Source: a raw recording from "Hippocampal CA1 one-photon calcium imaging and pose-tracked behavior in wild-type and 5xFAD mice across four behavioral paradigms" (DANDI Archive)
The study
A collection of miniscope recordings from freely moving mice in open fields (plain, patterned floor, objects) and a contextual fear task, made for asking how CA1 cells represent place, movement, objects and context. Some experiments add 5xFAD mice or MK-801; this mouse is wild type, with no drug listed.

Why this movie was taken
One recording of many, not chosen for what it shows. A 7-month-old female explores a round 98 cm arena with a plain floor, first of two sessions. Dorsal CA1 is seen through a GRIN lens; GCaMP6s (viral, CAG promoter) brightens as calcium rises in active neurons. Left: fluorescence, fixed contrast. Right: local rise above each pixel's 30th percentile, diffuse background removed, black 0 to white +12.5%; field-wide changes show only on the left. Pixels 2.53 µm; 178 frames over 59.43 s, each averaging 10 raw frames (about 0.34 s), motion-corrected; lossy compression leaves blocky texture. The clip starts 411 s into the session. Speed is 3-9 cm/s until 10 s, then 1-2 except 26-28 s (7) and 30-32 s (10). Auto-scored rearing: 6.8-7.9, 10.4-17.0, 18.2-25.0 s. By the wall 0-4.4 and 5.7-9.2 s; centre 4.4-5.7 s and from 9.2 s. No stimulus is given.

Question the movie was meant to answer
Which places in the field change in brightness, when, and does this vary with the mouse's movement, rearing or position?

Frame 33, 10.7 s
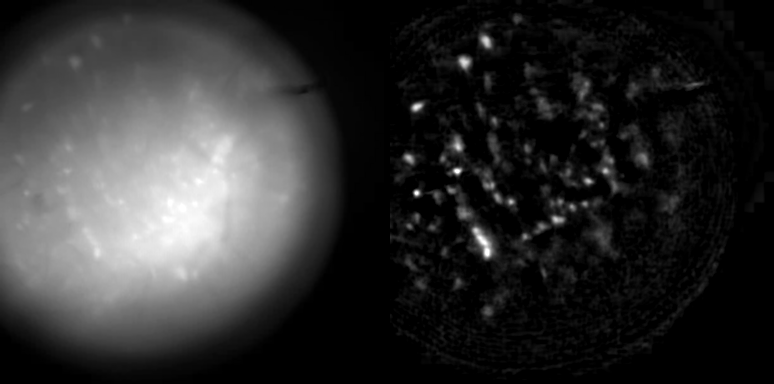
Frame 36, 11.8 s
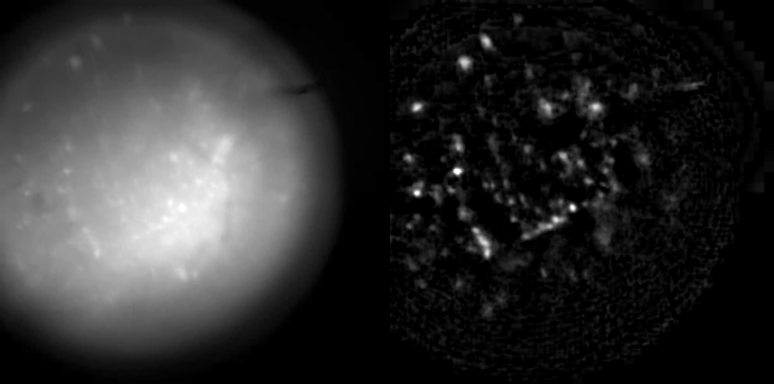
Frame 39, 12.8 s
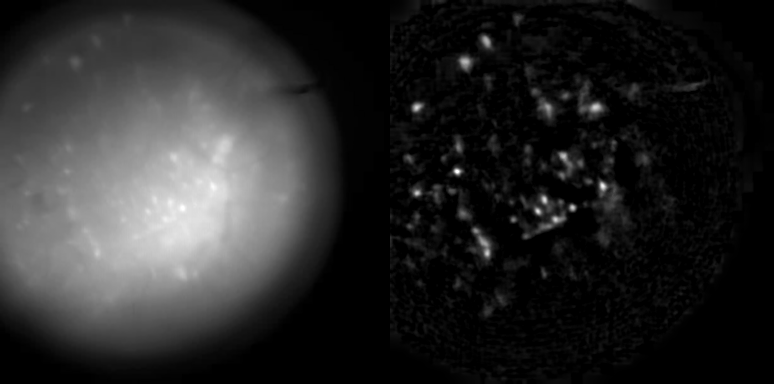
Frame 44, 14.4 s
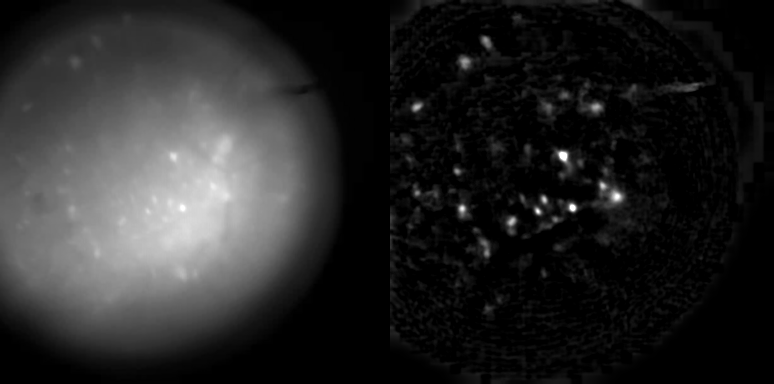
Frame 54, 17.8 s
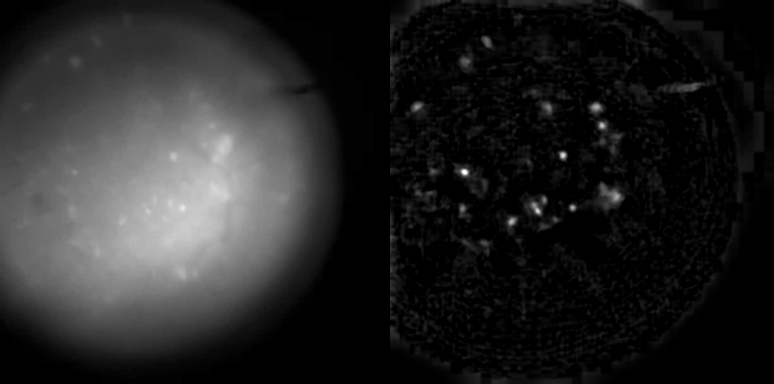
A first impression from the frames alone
Slow field-wide darkening (about 22%) that outlasts the long rear and recovers within about 2 s as the mouse comes down and walks. Frames: raw glow falls everywhere from about 10.4 to 17 s, shows no recovery at the scored rear end at 17.0 s, stays low through the second rear and regains about 15% between 25.2 and 27.2 s. Bleaching is excluded because it recovers. Known: summed neuropil GCaMP can follow locomotor state, and posture can alter focus, blood volume and pressure. Inference: the slow fall and faster recovery suggest a state variable (arousal, theta-linked input or haemodynamics) rather than a simple tissue jump. Single cells brightened against the trend, so population drive and shared signal separate.

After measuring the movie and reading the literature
Hippocampal glow dims when the mouse slows
The whole view of one mouse's hippocampus dims by about a fifth over several seconds and partly recovers, and because similar brightness changes followed travel speed rather than rearing in five of six movies, this is probably mostly the known drop in hippocampal activity at low speed, although speed alone predicts only about a third of this dip.

What is untested comes first: there is no calcium-independent channel, blood signal, field potential or behaviour video, so the cause of the dimming cannot be settled. Speed also fails to account for all of it. Slopes from three other movies predict a 6-8% dip where 21% is seen.

The dimming itself is clear in one episode. Glow falls 21% between about 10.8 and 17 s, ignores the scored rear end, stays low until 25.2 s and regains 15% in two seconds. The whole field takes part (97% of block-wise variance in one component). Fixed contrast, plain averaging and rigid alignment would not make this. Bleaching alone is excluded, but recovery is partial.

Rearing as such is not the cause: across 34 scored rears in six movies, 15 darken and the mean change is +0.2%, as in random windows. Travel speed repeats better. Glow follows detrended log speed in five of six movies (four of five mice), each ranking first of 30 time shifts, while H11, which never slows to 2 cm/s, goes the other way. Eleven of 14 abrupt slow-downs are followed by lower glow and nine of 12 starts by higher glow, but mean changes are only about 3% (p 0.028 and 0.010). The clearest case is H07, which dims from 1.17 to 0.90 of mean after stopping from 20 cm/s without a scored rear. In H01 a smoothed-speed model explains only 2%.

The most likely biology is ordinary: CA1 calcium activity is higher in running than in quiet waking (PMC6435325; PMC10641898), and one-photon background would sum many such cells and processes. This link is inferred. My cell-onset measure follows speed only weakly and fails in H11.

What remains unexplained is depth. At 2 cm/s or less in this movie, eight mostly rear-scored bins average 0.922 and fifteen others 0.992. Grooming or hunching scored as rearing could be a lower-activity state, but this is essentially one episode, and the other movies cannot test it properly.

Non-neural contributions stay open. Residual movement explains 3% of glow variance here but 52% and 31% in two other movies. Blood volume rises with running (PMC7713412), which should dim the field, opposite to what is seen. One global lamp gain is disfavoured because spatial profiles differ between events.

The claim of cells brightening against the trend is weak: at most four tiny spots, up to 6%. No source paper was found and the record does not mention field-wide glow.

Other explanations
1. Haemodynamics: about 15% as main cause, possible contributor. For: field-wide, seconds-scale; the one resolvable vessel's vessel/flank ratio tracks glow (0.577 to 0.539, r 0.88), which blood or scattered light could give. Against: hippocampal blood volume rises with running, CA1 peak about 1.6 s (PMC7713412), which should darken, not brighten, the field (inference). Vessel width measurement failed (nan).
2. Focus or tissue movement with posture: about 12%. For: first shift estimate correlated with glow r 0.66; shift alone R2 0.52 in H13 S2 and 0.31 in H06. Against: structure-restricted estimate gives main R2 0.03, static-pattern amplitude 1.00-1.05 in the dip, and no step at rear ends. Axial change of diffuse light is untested.
3. Rear-specific or grooming-like low state beyond speed: about 10% as the main cause. For: 0.922 vs 0.992 at <=2 cm/s in main, rear coefficient -0.079 main, -0.028 H13 S2. Against: effectively one low episode; rear coefficients +0.008, +0.037, +0.024, +0.042 in the other four movies; no matched bins in H13 S2, H07, H11 or H01 and one rear bin in H06; pooled rears null (15 of 34 fall).
4. LED or gain drift: under 3%. Upper-left/lower-right fractional ratio 1.55-1.67 in three events, 1.09 in the fourth, so not one global gain; changes follow speed elsewhere.
5. Bleaching alone: excluded by the rise; partial contribution not excluded.

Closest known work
Nearest, opened: PMC6435325. Freely moving mice, endoscopic GCaMP6 in hippocampus; calcium-event rates markedly higher in running (>3 cm/s) than in quiet wake. Same direction. Differs: cell events, no consistent relation to graded speed, neuropil examined around ripples. Left as new: only the whole-field size and time course (21% here, taus 1.7-2.4 s) in these one-minute clips, and the unexplained depth at equal speed.
PMC10641898 (opened): CA1 event rate rises from rest to running and older work is cited; cells, not background.
PMC7713412 (opened): hippocampal blood volume follows running, CA1 peak about 1.6 s, rats, ultrasound.
PMC8160329 (opened): weaker neurovascular coupling in CA1 than V1; does not test one-photon glow in passages read.
PMC13400744 (opened): active and quiet immobility differ in CA1 firing; head-fixed, spikes.
PMC12219470 (opened): two-colour CA1 miniscope with static dTomato, the control needed; comparison not reported in passages read.
PMC7047771 (opened): nothing relevant found. PMC10105745 (not opened, abstract): hippocampus needed during rears for memory.

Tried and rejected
Rear-locked averaging, 34 rears: null. Cell-onset area: weak and inconsistent. Speed model transferred from other movies: under-predicts the dip threefold. Matched low-speed rear test: possible only in main. First shift estimate r 0.66 not reproduced by the structure-restricted one, which however gave 0.52 and 0.31 R2 in two other movies. Kernel tau was chosen to maximise r, so kernel correlations are optimistic. Vessel width failed; an intensity correlation in a check gave nan and was dropped. Right-panel mean vs glow (r 0.82-0.95) not used because subtraction may leak. Not runnable: calcium-independent channel, LFP, head pitch, video of the scored rears, whole sessions.

